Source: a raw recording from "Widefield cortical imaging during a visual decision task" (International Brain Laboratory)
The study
Live widefield calcium imaging of the dorsal cortex in head-fixed mice that turn a wheel to report which side a grating is on. The collection holds similar excerpts from several mice and days, covering different contrasts, sides and outcomes.

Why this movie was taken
It is one excerpt of many, not chosen for what it shows, and may be uneventful. Left panel: fluorescence under 470 nm light. Right panel: change from the excerpt's own mean (mid-grey none, white +6%, black -6%), not corrected for blood flow, so brightness can mix calcium and vascular signals. One contrast is used for the whole movie. 417 frames, 0 to 40.0 s, about 0.1 s apart. Grating onsets (side, contrast; outcome): 1.8 s (left 25%; reward 2.0), 5.7 (right 6.25%; error 5.9), 10.5 (right 25%; reward 10.8), 14.3 (right 100%; reward 14.6), 18.4 (left 100%; reward 18.9), 25.3 (left 25%; reward 25.5), 29.3 (right 0%; error 29.8), 33.5 (right 25%; reward 33.8), 37.7 (left 0%; reward 37.9). At 0% no grating is visible. Scale, orientation, mouse line and indicator are not given; wheel movement is not shown.

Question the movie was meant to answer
Does fluorescence across the dorsal cortex change around gratings, choices and outcomes, and if so where and when, or does it vary independently of them?

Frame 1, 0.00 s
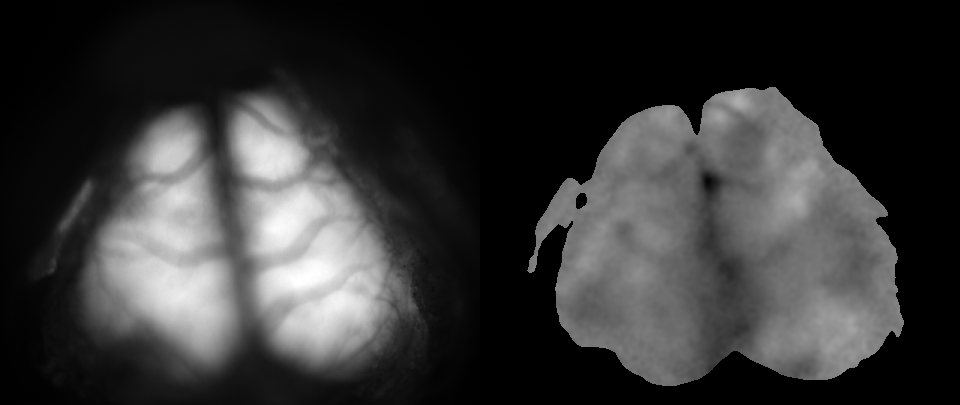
The two hemispheres of a mouse's dorsal cortex are seen here from above, split by the midline, where the superior sagittal sinus runs, with branching surface veins showing dark because haemoglobin absorbs the light. The narrow end is probably frontal and the broad end probably visual and retrosplenial, with motor and somatosensory areas between. Calcium entering active neurons should brighten an indicator, so each patch reports pooled activity of many cell bodies and their processes. Active tissue also draws in blood, which, in other widefield work, darkens uncorrected fluorescence about a second later. In this task a grating should drive visual cortex opposite its side, while wheel turning, licking and reward often engage much wider areas on both sides.

The cortex is now between events, 1.8 s before the first grating, and most of it sits close to its own average. Activity is not uniform, though: modest bright patches lie in the lateral frontal-to-middle part of the more fully exposed hemisphere and near its back edge, so that tissue is probably somewhat active without a grating. The midline strip is below average, darkest at a small spot near its frontal end. Because this follows the sinus, blood volume or slight brain movement explains it better than quiet neurons.

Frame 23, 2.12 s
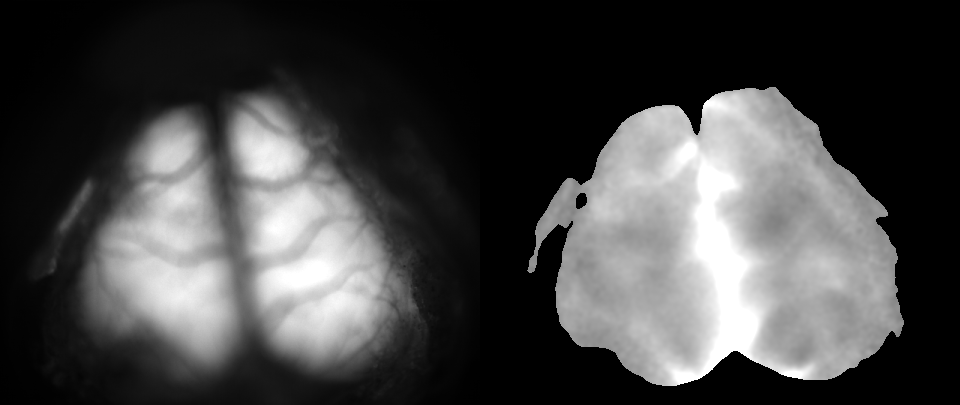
Both hemispheres are now above average together, about 0.3 s after the left grating and 0.1 s after the reward, with no clear extra rise in one hemisphere's visual area. This is therefore not the one-sided response a left grating should give. Widespread calcium entry linked to wheel turning, licking or arousal is possible, but the timing argues for caution. The sinus and the back edge had already darkened strongly by 1.73 s, just before the grating, and then reversed to very bright within 0.4 s. A smaller frontal midline brightening came and went around 0.4 s, with no trial event. Swings this large and fast along a vein suggest shifting venous blood or brain movement, perhaps as the animal moved, rather than the slower inflow that follows neural activity.

Away from the midline, paired lateral patches brightened at 0.67 s, and the lateral back cortex of both sides stood out by 1.73 s. That symmetry fits spontaneous, bilaterally coordinated activity before the grating.

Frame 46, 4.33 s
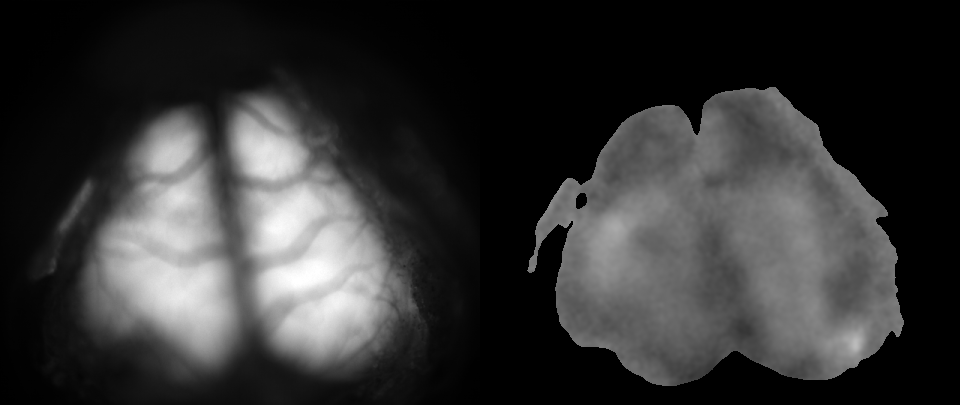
The visual areas at the back of the cortex produced the clearest burst so far, while the widespread rise around the reward faded. Posterior cortex dipped on both sides at 2.88 s, recovered, then brightened strongly at 3.46-3.56 s, more in the better-exposed hemisphere. The medial part faded first, and the lateral back patch there stayed high until 3.85 s, shrinking to a small spot by 4.33 s. This sub-second rise and fall, away from the sinus, fits synchronous calcium entry better than blood flow alone.

The burst came 1.8 s after the grating and 1.6 s after reward, too late for an onset response. In the standard version of this task the grating stays for 1 s after a correct choice (PMC8137147), so an offset response is possible, as is spontaneous activity. The earlier dip could be reduced firing or blood inflow.

The frontal sinus followed a different course. It faded towards average by 3.75 s, when the lateral patch was strongest, flashed again at 3.94 s and was below average by 4.33 s. That mismatch supports a local origin for the burst and a vascular or movement origin for the sinus signal.

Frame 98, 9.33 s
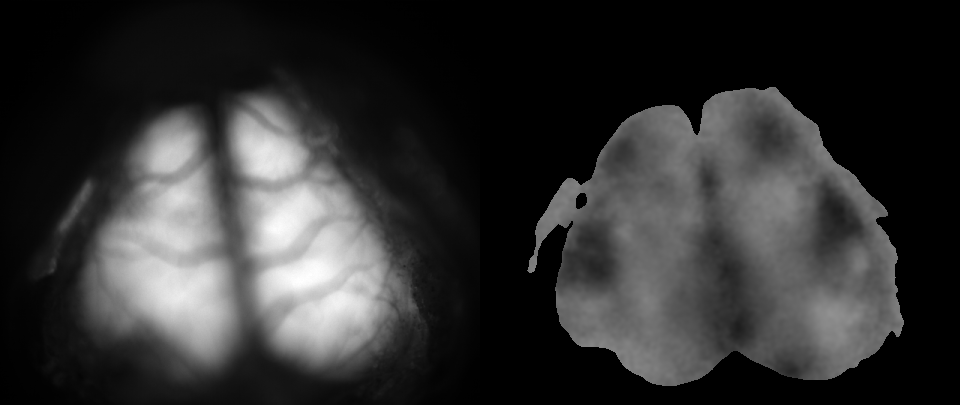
The cortex repeats its widespread rise around a choice, then runs through strong regional bursts with no trial event. At 5.96 s, just after the error, most of both hemispheres and the sinus are bright, as at the rewarded choice. Reward is therefore not required; wheel movement or arousal could be shared causes, with vascular or motion signals mixed in. Lateral back cortex of the less-exposed hemisphere is also bright, but it had been climbing since about 5.0 s, so the faint right grating did not start it. Its counterpart in the better-exposed hemisphere was already dark at 5.19 s, from delayed blood inflow or reduced firing.

At 7.79-7.98 s posterior cortex, probably retrosplenial and visual, brightens past +6% on both sides while paired middle, probably sensorimotor, patches fall to about -6%. Such opposite changes do not fit one shared vascular signal and suggest competing networks. The posterior burst is over by 8.17 s, when lateral, probably somatosensory cortex fires on both sides, lasting longer in the better-exposed hemisphere; whisking or limb movement could drive this. That hemisphere's lateral visual patch then peaks at 8.56-8.65 s. By 9.13 s posterior midline cortex is dark, and by 9.33 s lateral patches are dark on both sides, which fits activity ending, followed by blood inflow or suppression.

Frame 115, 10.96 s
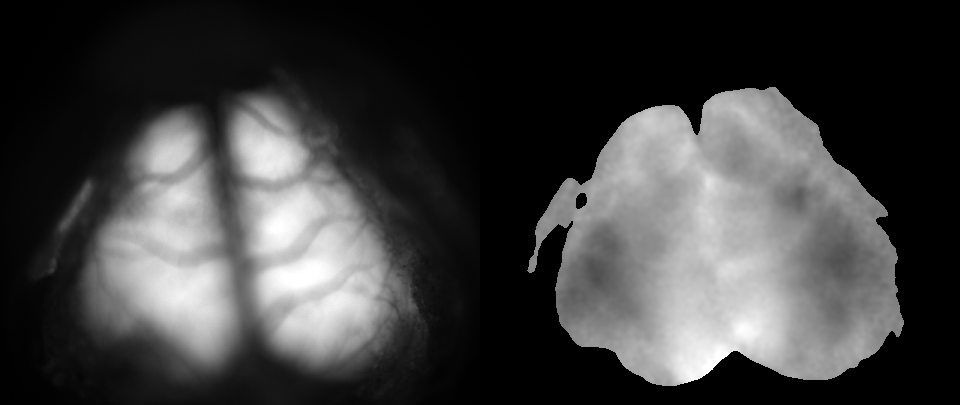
The posterior medial cortex, probably retrosplenial with adjoining visual areas, swings from quiet to strongly active on both sides as the trial begins, and the rise then becomes widespread. At 10.38 s, before the 10.5 s grating, the back edge was very dark on both sides, near -6%. Recovery was already well under way at 10.48 s, and paired lobes flanking the midline were bright by 10.58-10.67 s. In a comparable wheel task, visual cortex needs about 50 ms to respond to a grating (PMC8324299), so neither the grating nor the go tone sounded with it is likely to have started this swing. It also came before the reward. Its speed and its place beside the sinus, rather than along it, favour synchronous calcium entry, perhaps a rebound from the preceding dip.

That dip deepened from 9.90 s. The standard task requires a still wheel before each grating (PMC8137147), so quiescence could explain it, as could delayed blood inflow.

Lateral cortex stayed dark on both sides, deepest at 10.67 s, so the posterior lobes did not rise with it. By 10.96 s, after reward, most cortex is bright, again as at earlier choices. The brief flash along the sinus and its tributary veins at 9.62 s is vascular or movement-related.

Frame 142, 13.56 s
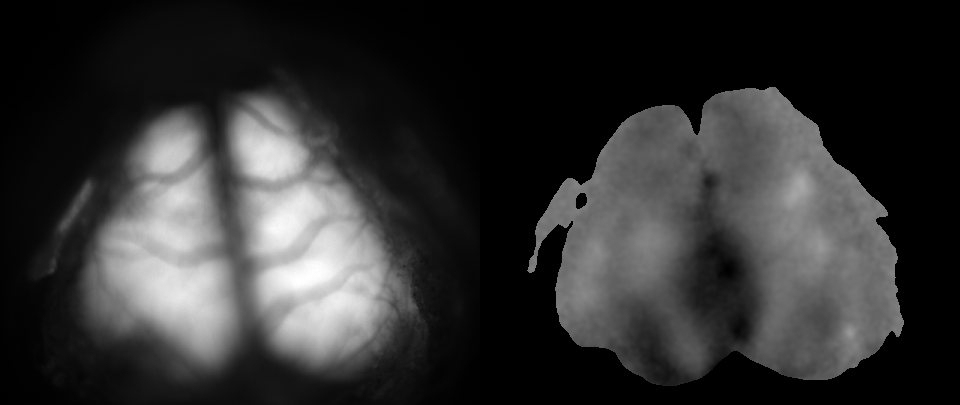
The posterior medial cortex, probably retrosplenial with adjoining visual areas, fires twice after the reward. Its lobes had faded by 11.35 s, then brightened strongly on both sides at 11.83 s, about 1 s after reward. They fell below average at 12.12 s and fired again, more strongly, from 12.31 to 12.69 s. In the standard task the grating disappears near the first burst (PMC8137147), so an offset response is possible there, but the second burst has no marked event; rebound from the dip, licking or arousal could contribute. The first trial's burst spread more laterally, so a fixed post-reward response is not established.

The sinus and its tributaries flashed at 11.35 s, when these lobes were dim, and the frontal sinus stayed above average through the 12.12 s dip, so this vascular or movement signal is largely separate.

Meanwhile lateral posterior patches were dark on both sides, deepest near 12.1-12.2 s in the better-exposed hemisphere at about -6%, from reduced firing or blood inflow.

By 13.56 s a broad dark zone flanks the posterior midline, wider than the sinus. Delayed blood inflow may contribute, but it centres ahead of the burst. Pre-grating quiescence is another possibility, as posterior dimming also preceded the 10.5 s grating.

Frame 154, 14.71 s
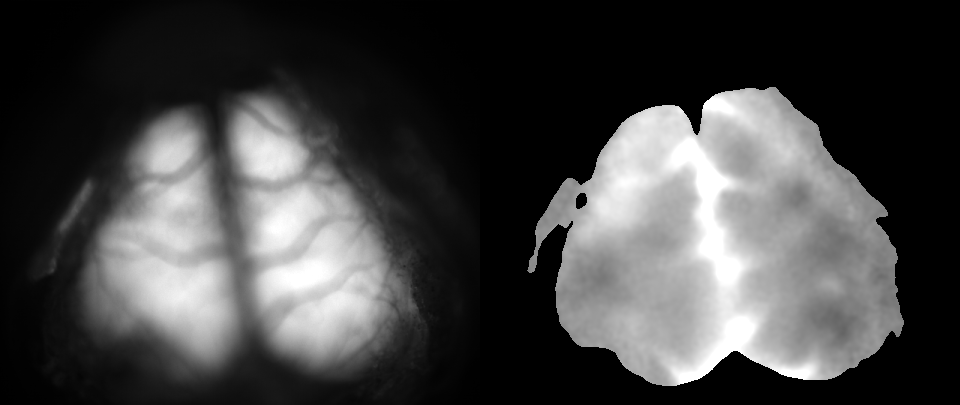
Even a full-contrast grating draws no clear one-sided rise from visual cortex. At 14.52 s, 0.2 s after the right grating, the posterior midline cortex is only slightly bright on both sides, while a lateral back patch in the better-exposed hemisphere darkens. That patch was already faintly dim at 14.33 s, so the grating may not have started it.

By 14.71 s, just after reward, most cortex is above average, as at earlier choices, most strongly in frontal-lateral cortex of the less-exposed hemisphere. Motor activity for turning or licking could contribute. The sinus and back edge, however, flip from dark or neutral to very bright in about 0.2 s, which suggests brain movement or a venous shift.

The earlier dark posterior zone moved to the back edge on both sides by 13.75 s and largely cleared by 13.94 s. This is too brief for the delayed blood inflow I suggested; a travelling drop in neural activity is more likely. Because it ended before the grating, sustained pre-grating quiescence is also less likely.

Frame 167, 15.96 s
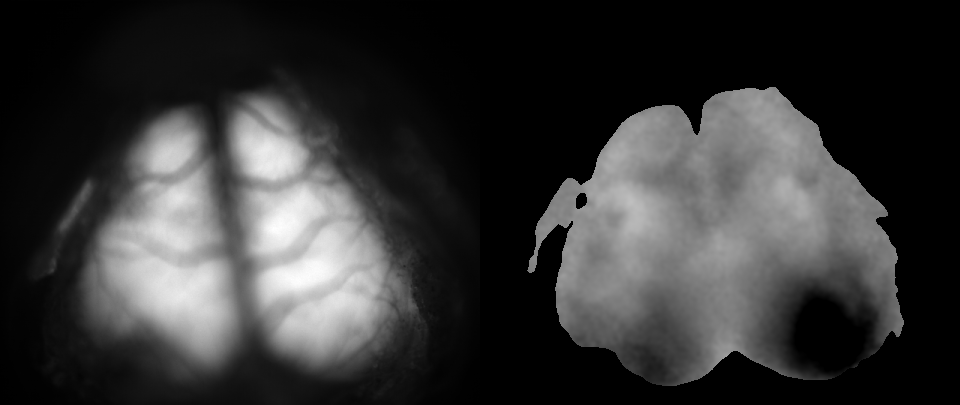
Posterior lateral cortex of the better-exposed hemisphere, probably visual cortex, undergoes the strongest local drop so far, while the widespread rise around the choice fades. The drop begins at 15.10 s as a broad dimming of posterior cortex on both sides. By 15.38 s the medial lobes have recovered, leaving a lateral patch that deepens until its centre falls below -6% at 15.96 s. The other hemisphere's back edge dims only weakly.

Starting about 0.8 s after the full-contrast grating, this could include delayed blood inflow to visually driven tissue. However, the patch showed no clear earlier calcium rise, and the initial medial dip cleared too quickly for blood alone, so reduced firing probably contributes. The grating's expected offset, near 15.6 s in the standard task, cannot have started the drop but might deepen it.

The sinus repeatedly flips between bright and neutral while the patch steadily darkens, so vein-related movement does not explain the patch. Paired lateral frontal-to-middle patches stay modestly bright, perhaps from continued licking.

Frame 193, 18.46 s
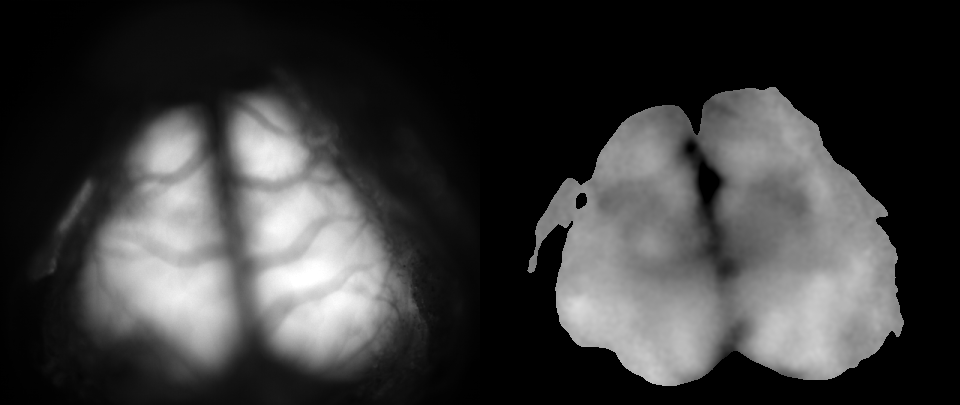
The posterior medial cortex, probably retrosplenial with adjoining visual areas, fires again on both sides, this time without a trial event. After a dip on both sides at 16.54 s, its paired lobes are slightly bright at 17.21 s, peak at 17.60 s, more strongly in the less-exposed hemisphere, and drop back within 0.1-0.2 s. This comes 3 s after reward and 0.8 s before the left grating, so grating onset or offset is not needed, although unseen movement or arousal could drive it. It also weakens my link between pre-grating stillness and posterior dimming.

Frontal-to-middle cortex darkens on both sides as the lobes peak, perhaps through opposing activity across networks. The lateral posterior drop had more than half recovered by 16.83 s and was over by 17.12 s, a time course that still allows both reduced firing and blood inflow. That same visual patch of the better-exposed hemisphere then brightens alone at 18.08-18.37 s, to nearly +4%, just before the grating. A high level there soon after onset will therefore not by itself show a visual response.

The sinus darkens from 16.83 s and stays very dark, starting before the burst, so a venous or movement signal is likelier than its consequence. At 18.46 s the full-contrast grating is only about 0.06 s old, too early to judge a visual response.

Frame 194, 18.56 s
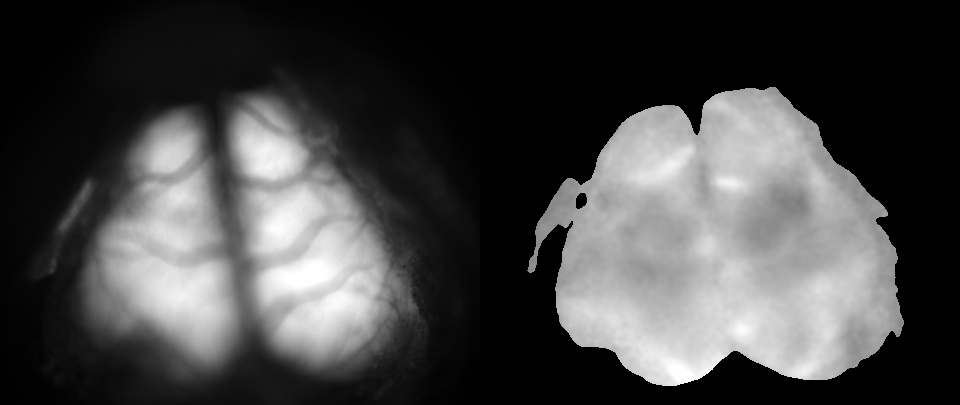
The brain or its venous blood shifts abruptly about 0.16 s after the full-contrast left grating, probably because the mouse has begun to move. Within one frame, 0.1 s, the frontal sinus goes from below -6% to near or slightly above its average, while narrow bright bands appear along the frontal tributary veins on both sides. A change this fast and shaped like the vessels is unlikely to be calcium entry. Sideways displacement of the tissue is too small to explain it; venous filling or movement towards or away from the lens fits better.

The surrounding cortex brightens too, by about 1.5% even away from the midline and 0.3 s before reward. The widespread rise therefore starts here without reward, which fits turning the wheel or arousal: in a comparable wheel task, activity spreads across both hemispheres 0.15-0.2 s after a grating, before movement (PMC8324299). The vascular shift could contribute to it.

Posterior cortex was already bright on both sides and rises about equally, with no clear one-sided gain, so a visual response to the left grating is still not evident. The paired middle patches stay relatively dim, more so in the better-exposed hemisphere; their dimming predates the grating and does not flip with the veins, so it is probably a separate signal.

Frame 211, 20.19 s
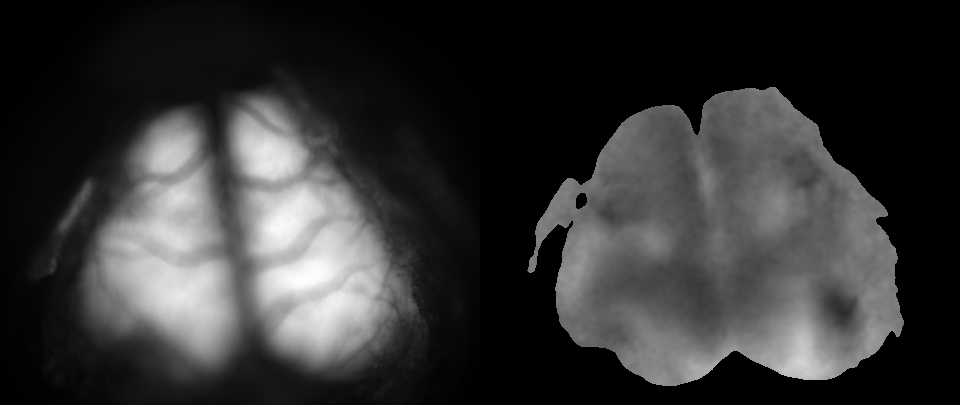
The widespread rise becomes the strongest of the movie so far, peaking at 18.65 s, 0.25 s before reward, as the sinus flashes along its length. Turning the wheel or arousal could drive the cortex, with vascular or movement signals mixed in; reward cannot have started it.

Visual cortex then gives its clearest candidate response. From 18.65 to 19.42 s a lateral back patch of the better-exposed hemisphere stays above +5%, while its counterpart falls back to about +2%. If this hemisphere is the right one, that is the side expected for a left grating. However, the patch had already brightened alone just before the grating, at 18.08-18.37 s, so spontaneous activity or movement could explain it. It fades by 19.90 s and is the darkest spot at 20.19 s, which fits delayed blood inflow, perhaps with reduced firing.

Frontal-lateral cortex of the less-exposed hemisphere, probably motor or orofacial, also brightens before reward. It did so after the right grating too, so it is not tied to grating side.

The sinus dims at 19.04 s and flashes again at 19.13 s, fading over about a second. Most cortex falls below average by 20.19 s, consistent with widespread blood inflow, though paired middle patches are relatively spared. No medial posterior burst follows the grating's expected offset near 19.9 s, weakening the offset explanation.

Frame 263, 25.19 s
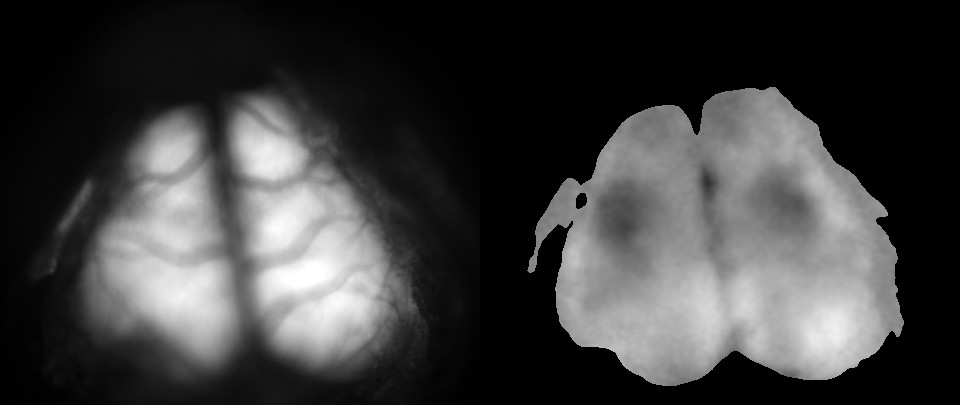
The cortex passes through large swings with no trial event, and at 25.19 s, 0.1 s before the next grating, its posterior areas are already bright on both sides, so a high level just after onset will not by itself show a visual response. This wait after a choice is longer than earlier ones; in the standard task the grating is held back until the wheel is still (PMC8137147), so the mouse probably kept moving.

Posterior medial, probably retrosplenial cortex darkens to about -5% on both sides at 21.44 s while the sinus is near average, then brightens at 22.02 s while the sinus is dark. This mismatch supports a local, probably neural, contribution. At 22.40 s the sinus and every visible tributary vein turn dark together, and by 22.69 s a wedge of posterior midline tissue joins them. Venous filling or brain movement explains that phase better, so not every midline dimming can be read as reduced firing. The wedge darkens again at 24.33 s.

Away from veins, a focal lateral patch in the less-exposed hemisphere, perhaps limb or orofacial sensorimotor cortex, bursts at 23.37 s with a weaker counterpart opposite, which fits local calcium entry. By 25.19 s paired patches there are dark on both sides. Blood inflow may contribute, but similar faint dimming at 22.69 s preceded the burst, favouring reduced activity opposite the posterior cortex.

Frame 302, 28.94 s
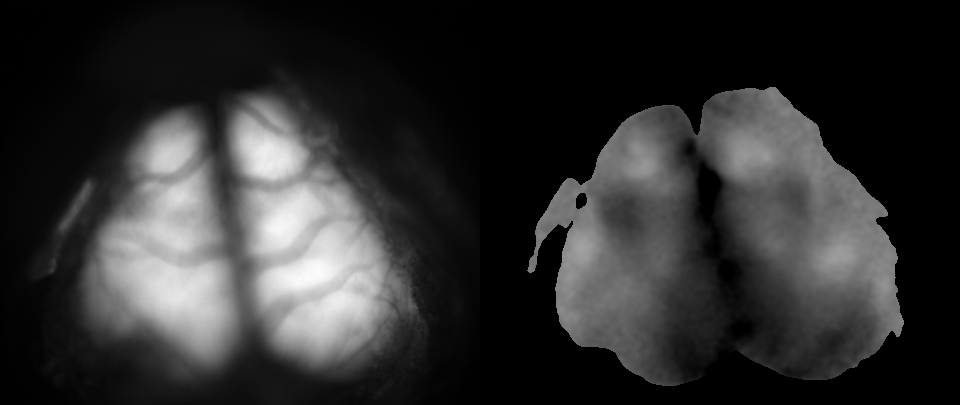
The choice again accompanies a widespread rise and a strong sinus flash, at 25.48-25.58 s. The lateral visual patch of the better-exposed hemisphere, bright before the left grating, climbs further to nearly +6% at 25.29-25.38 s while its counterpart barely changes. This is the side that brightened after the previous left grating, but the patch had been ramping since about 24.9 s and peaks within 0.1 s of onset, so the grating is unlikely to have caused most of it. It fades by 25.77 s and is dark by 26.44 s; this lag of about a second fits blood inflow following the earlier brightening, perhaps with reduced firing.

The posterior medial cortex, probably retrosplenial with adjoining visual areas, then swings between trials. Paired spots darken to about -5% at 27.69-27.88 s while the sinus is only mildly below average, and mildly bright lobes follow at 28.27 s while the sinus is dark. This mismatch supports a local, probably neural, contribution. By 28.94 s, 0.4 s before the next grating, a broad dark wedge merges with a sinus below -6%, so venous filling or movement must be suspected there, with reduced firing possibly added.

Paired frontal patches stand out modestly at 28.94 s, before any grating, perhaps reflecting movement or preparation.

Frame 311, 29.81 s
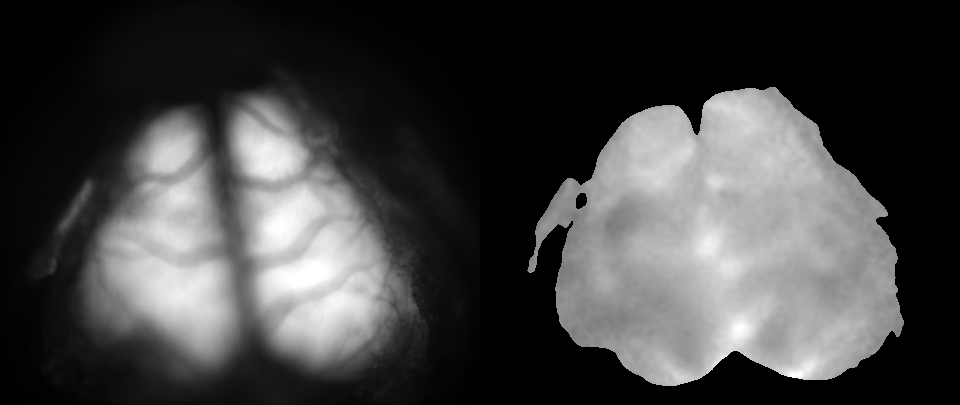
Medial posterior cortex, probably retrosplenial, rebounds on both sides before the trial begins. Its dark wedge deepens below -6% at 29.04 s, yet paired lobes are mildly bright by 29.23 s, just before the 29.3 s onset, while the frontal sinus remains very dark. Venous filling or movement shared with the sinus therefore cannot explain the whole wedge, and renewed synchronous firing probably contributes to its reversal. As in the similar swing near 10.5 s, neither a grating nor the go tone is needed to start it. The lateral back patch of the better-exposed hemisphere recovers more slowly.

The widespread rise then starts with no visible grating. Between 29.52 and 29.62 s the sinus returns almost to average and frontal cortex brightens on both sides, about 0.2 s before the error; by 29.81 s nearly everything is bright. Neither visual drive nor error feedback is thus required to start it. Wheel movement or arousal fits, perhaps triggered by the go tone of the standard task, but the bright spots along the sinus show that a vascular or movement signal is again mixed in.

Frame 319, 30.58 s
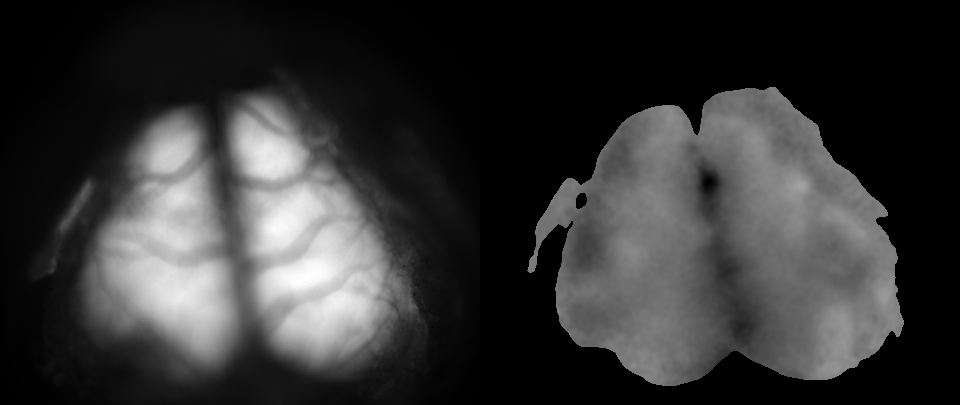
The widespread rise fades quickly after the error, while the sinus reverses even faster. Cortex away from the midline loses about a third of its rise in 0.1 s and nearly all by 30.2 s, which could be falling calcium, but the sinus flips from bright to dark at 29.90 s, within one frame, and its frontal spot stays strongly dark from 30.10 s. That step was probably brain movement or a venous shift, and it may account for part of the cortical fall.

Away from the sinus, back cortex of the better-exposed hemisphere remains modestly bright from 29.90 to 30.29 s, then fades. It is weaker than the candidate response near 19 s, at most about +3% against +6%, and lies more medially and closer to the back edge, so it is probably not the same patch and says little about that response. With no visible grating, movement or arousal could drive it.

In the same hemisphere, a lateral, probably sensorimotor patch brightens at 30.19-30.29 s and weakens by 30.48 s, fitting a brief local burst, perhaps from limb or facial movement after the error. Posterior midline tissue darkens by 30.48 s, but its continuity with the sinus leaves venous filling or movement as likely as reduced firing.

